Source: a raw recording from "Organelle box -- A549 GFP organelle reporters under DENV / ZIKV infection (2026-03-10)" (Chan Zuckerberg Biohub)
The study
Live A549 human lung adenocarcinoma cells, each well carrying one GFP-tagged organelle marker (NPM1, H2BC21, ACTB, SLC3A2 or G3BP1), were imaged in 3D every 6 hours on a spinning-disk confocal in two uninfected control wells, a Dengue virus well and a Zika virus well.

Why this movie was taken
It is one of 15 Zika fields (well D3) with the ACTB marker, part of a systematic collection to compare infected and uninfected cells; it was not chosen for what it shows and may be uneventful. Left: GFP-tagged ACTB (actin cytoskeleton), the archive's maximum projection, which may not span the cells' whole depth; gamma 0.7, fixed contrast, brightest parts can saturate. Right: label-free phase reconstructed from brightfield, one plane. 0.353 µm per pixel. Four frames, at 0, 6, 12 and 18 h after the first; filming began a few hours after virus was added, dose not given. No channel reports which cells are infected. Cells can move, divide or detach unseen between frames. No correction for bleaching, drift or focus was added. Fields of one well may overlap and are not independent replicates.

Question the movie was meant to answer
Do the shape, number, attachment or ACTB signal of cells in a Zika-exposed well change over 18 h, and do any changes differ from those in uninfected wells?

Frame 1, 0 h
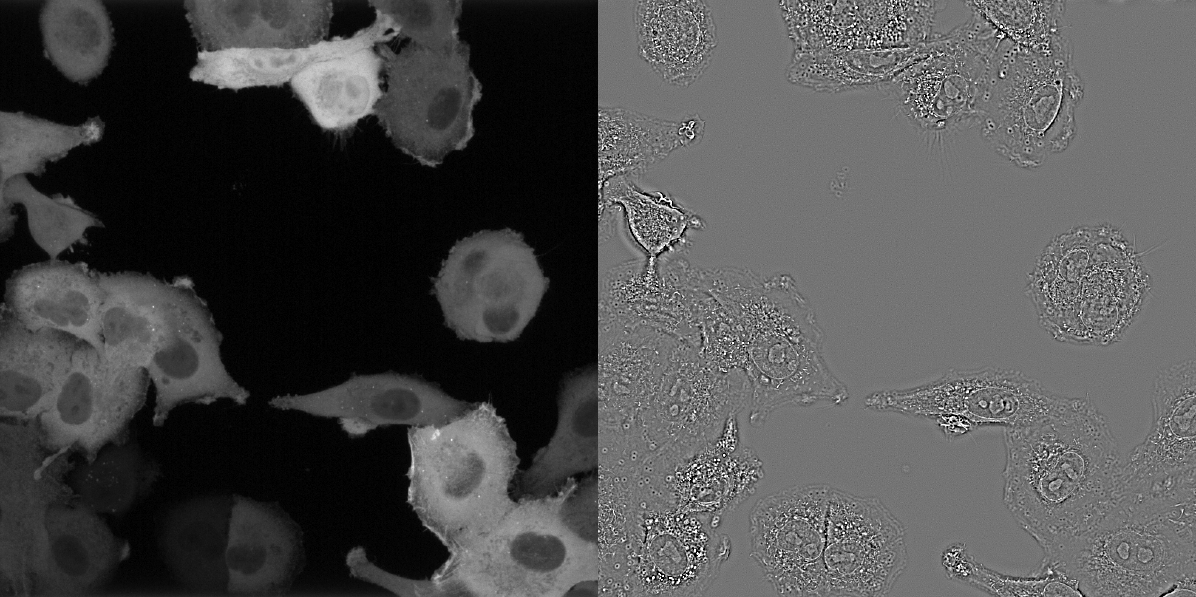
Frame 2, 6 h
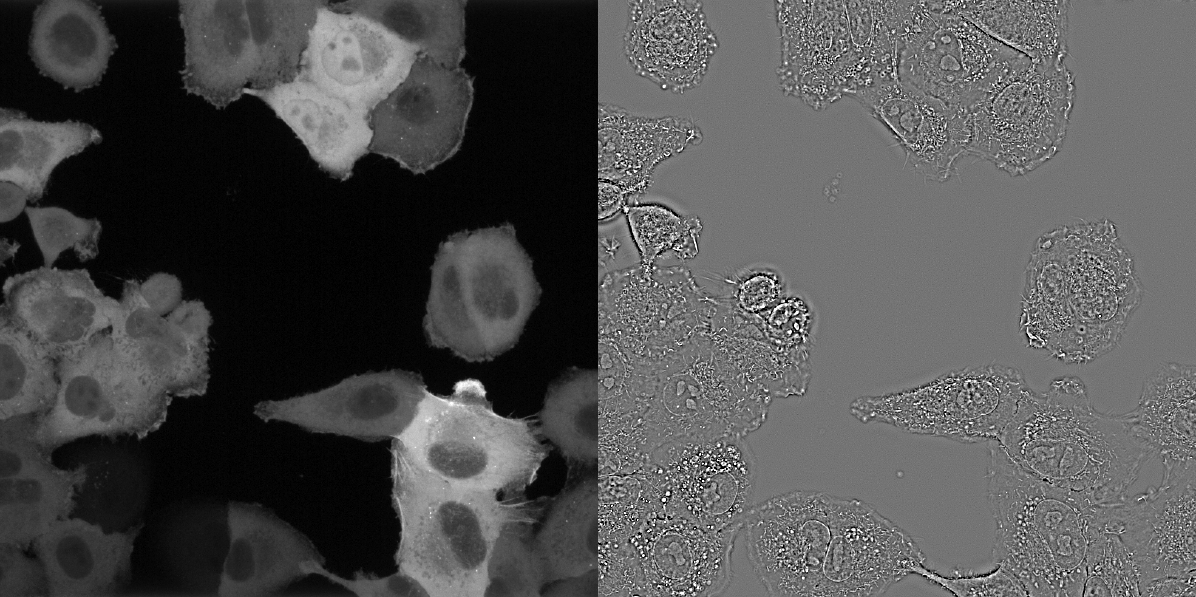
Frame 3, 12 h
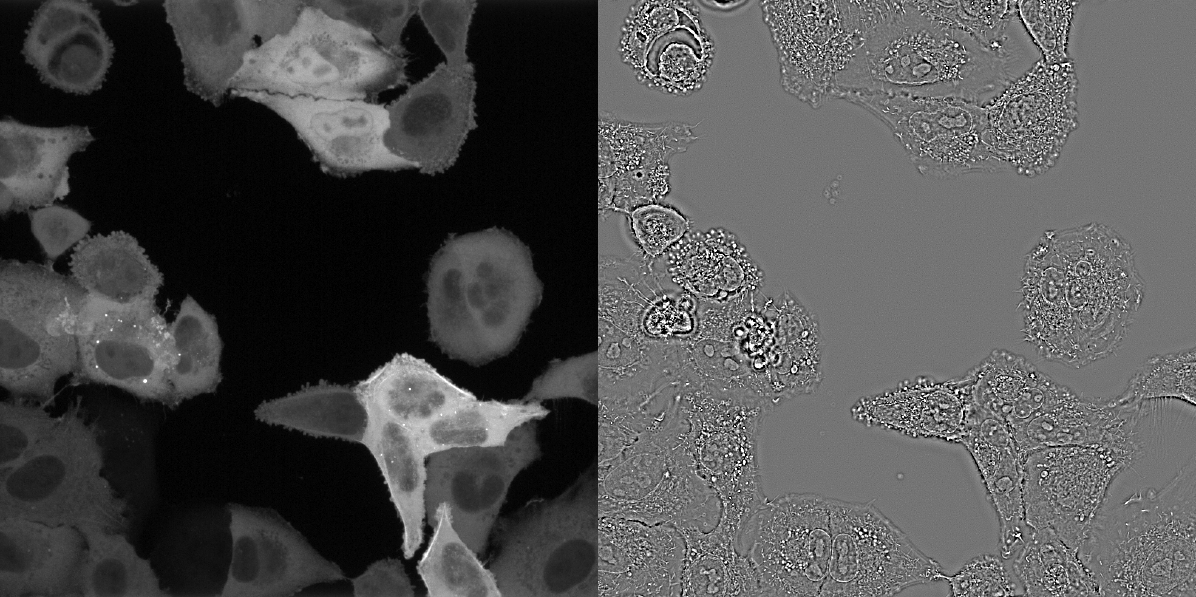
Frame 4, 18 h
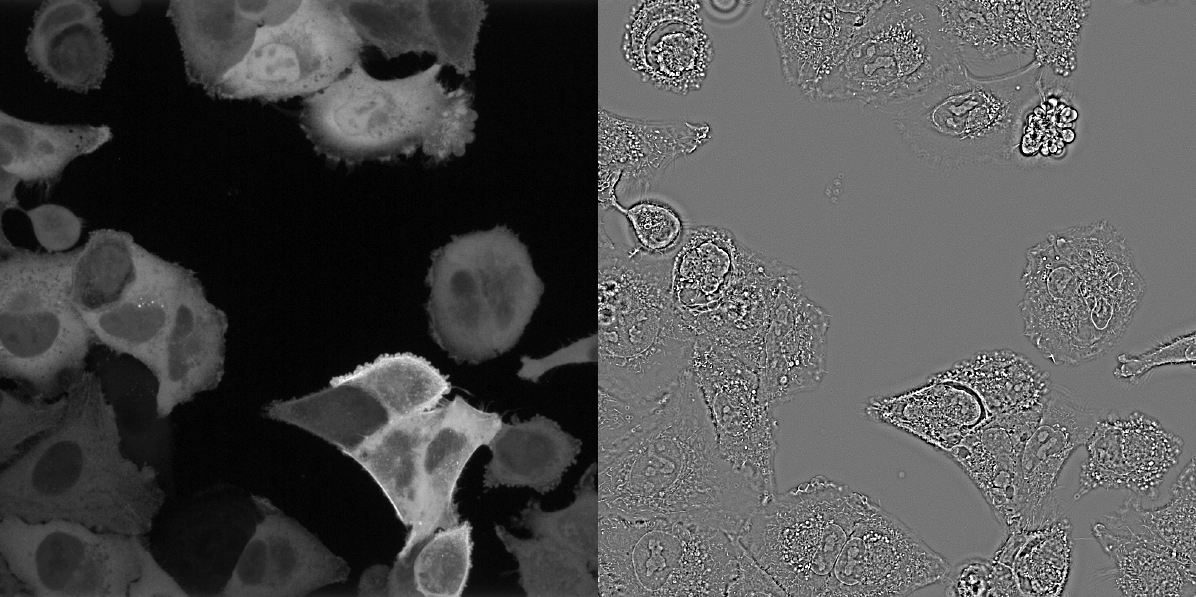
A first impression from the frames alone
A crescent-bounded body appears in a cell that had no visible partner to engulf. Seen: at 0 and 6 h this cell stands alone, with one nucleus-like ACTB-poor region. At 12 h it holds a rounded body half-ringed by an ACTB-poor crescent with strong phase contrast, and this persists at 18 h. Known: entosis needs a second cell, although division can drive entosis between daughters, and Zika is reported to cause large ER-derived vacuoles in some cell types. Inference: no neighbour touches it at 0 or 6 h and its outline grows little. A vacuole indenting the cell's own nucleus and cytoplasm, or a division followed by uptake of one daughter, therefore deserves as much weight as classical entosis. An arrival during the unseen interval is still possible.

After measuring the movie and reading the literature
Lone Zika-exposed cell forms a crescent vacuole
Between 6 and 12 hours, one isolated lung cancer cell in a Zika-exposed well developed a large crescent-shaped, fluid-like space around a rounded body; this looks slightly more like the cell's own interior vacuolating than one cell inside another, but without membrane or DNA labels neither that nor a role of the virus could be tested.

What could not be tested comes first. There is no membrane, DNA, ER or Zika label; Dengue fields were not opened; and nobody measured how often control cells show the 6 h feature described below. Cause and mechanism are therefore open.

What is seen: one cell near the upper-left corner stands apart from visible neighbours in 4 of 4 frames, though the top edge cuts it. At 12 h it holds a rounded body about 13 µm wide, half-ringed by a smooth crescent almost empty of actin signal (0.038, against 0.200 in cytoplasm). The crescent persists at 18 h. It appears in single-plane phase too, so the projection did not create it.

What is the body? No nucleus or actin rim is resolved in it, and the cell gained no GFP when it appeared. At 6 h an intermediate zone lies on one side of the nucleus, in 1 of 4 directions profiled, where the body is later found. These favour an origin inside the cell. One spindle cell in this field and one isolated cell in another Zika field show partly similar changes, and 0 of 3 uninfected fields did.

Several results go the other way. The nucleus-like area falls from 139 to about 68-97 µm², as an unseen division would give, and daughter-into-daughter entry would add no GFP. Visible cell area rose by 31% from 0 to 12 h. A maximum projection can hide an inner nucleus or rim, and a middle-left cell that seems enclosed by a neighbour at 18 h also shows no clear nucleus. In both comparison cells the core seems to contain the nucleus, unlike here. The 6 h zone is brighter than the later body and could be ordinary organelle-rich cytoplasm.

I commit to single-cell vacuolation at about 57%, against 20% for an engulfed daughter, 16% for an arriving cell and 7% for other causes. That Zika caused it stands at about 35%: 1 of 2 other Zika fields against 0 of 3 controls, unblinded, cannot show an effect, and the automatic detector failed. The first reader's caution about entosis is supported; a viral vacuole is not shown.

The dataset has no paper. Nearest opened is Zika vacuolization in myoblasts; one-sided clustering of Zika replication vesicles in A549 and perinuclear ER compartments in HeLa are also known. What is left as new is one cell's sequence. The archive's z-stack and predicted membrane and nucleus channels could decide between the readings.

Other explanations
1. Unseen division at 6-12 h, one daughter entering the other: about 20%. For: daughter-into-daughter entry is documented (PMC5505699); nucleus-like area falls to 68-97 µm²; no GFP gain expected, so the GFP result does not count against it. Against: no nucleus or rim resolved in the body; 6 h zone.
2. Uptake of a cell arriving past the top edge or floating: about 16%. For: an out-of-focus round object lies beside this cell at 12-18 h; a middle-left cell free at 12 h seems enclosed by a neighbour at 18 h; area up 31%. Against: no GFP gain (weak: edge crop, projection), no inner nucleus.
3. The body is or contains the nucleus (about 12%, counted within single-cell origin). For: body GFP 0.110 is near nuclear 0.102; both comparison cells have the nucleus in the core. Against: a separate nucleus-like region remains, though its identity is unproven without DNA label.
4. Fold, overlying cell or other: about 7%. Against: closed host rim in GFP and phase.
Non-viral stress could give the favoured structure; 0 of 3 control fields does not exclude it.

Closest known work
Nearest opened: PMC7508361, paraptosis-like vacuolization in Zika-infected human myoblasts at 48 h, by electron microscopy. Same: vacuolation after Zika. Differs: cell type, later, infection verified. Left as new: one live A549 cell with a single giant crescent round a body, at 6 h spacing.
- PMC13288479, opened (one-sided clustering in the abstract): Zika and West Nile replication vesicles cluster on one side of the nucleus in A549 as aggresomes. Same cell line and asymmetry; no giant vacuole in the passages read.
- PMC10754076, opened: Zika gathers ER into a perinuclear compartment of 50-300 µm² in HeLa cells. Same: size and position. Differs: ER and viral labels; no crescent vacuole in the passages read.
- PMC9555206, opened: vacuoles in Zika-infected neural progenitors, more at 72 h.
- PMC5505699, opened: mitotic entosis, including daughter into daughter. Same outline; no virus, inner cells demonstrated.
- PMC5470047 (Monel 2017, Zika massive vacuolization): tried, not in the open collection; known only through checks.
- PMC10907354, PMC7563411: abstracts only; crescent host nucleus and large vacuole as entosis criteria.

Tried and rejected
- Automatic detector of GFP-dim patches: 6-53 hits per frame in Zika and control fields alike, mostly nuclei and cell borders; not selective, so not evidence. Replaced by unblinded inspection of phase at 6-18 h.
- Summed GFP as proof of no arrival: weakened by edge cropping and projection, and silent on daughter entosis.
- Nuclear area as proof of division: threshold and shape dependent; kept as evidence against my reading.
- Middle-left cell at 18 h and bottom-right cell at 18 h: ambiguous between enclosure, overlap and vacuolation; not counted.
- Not run: plateau frequency in control cells, Dengue fields, frame registration to the cell.

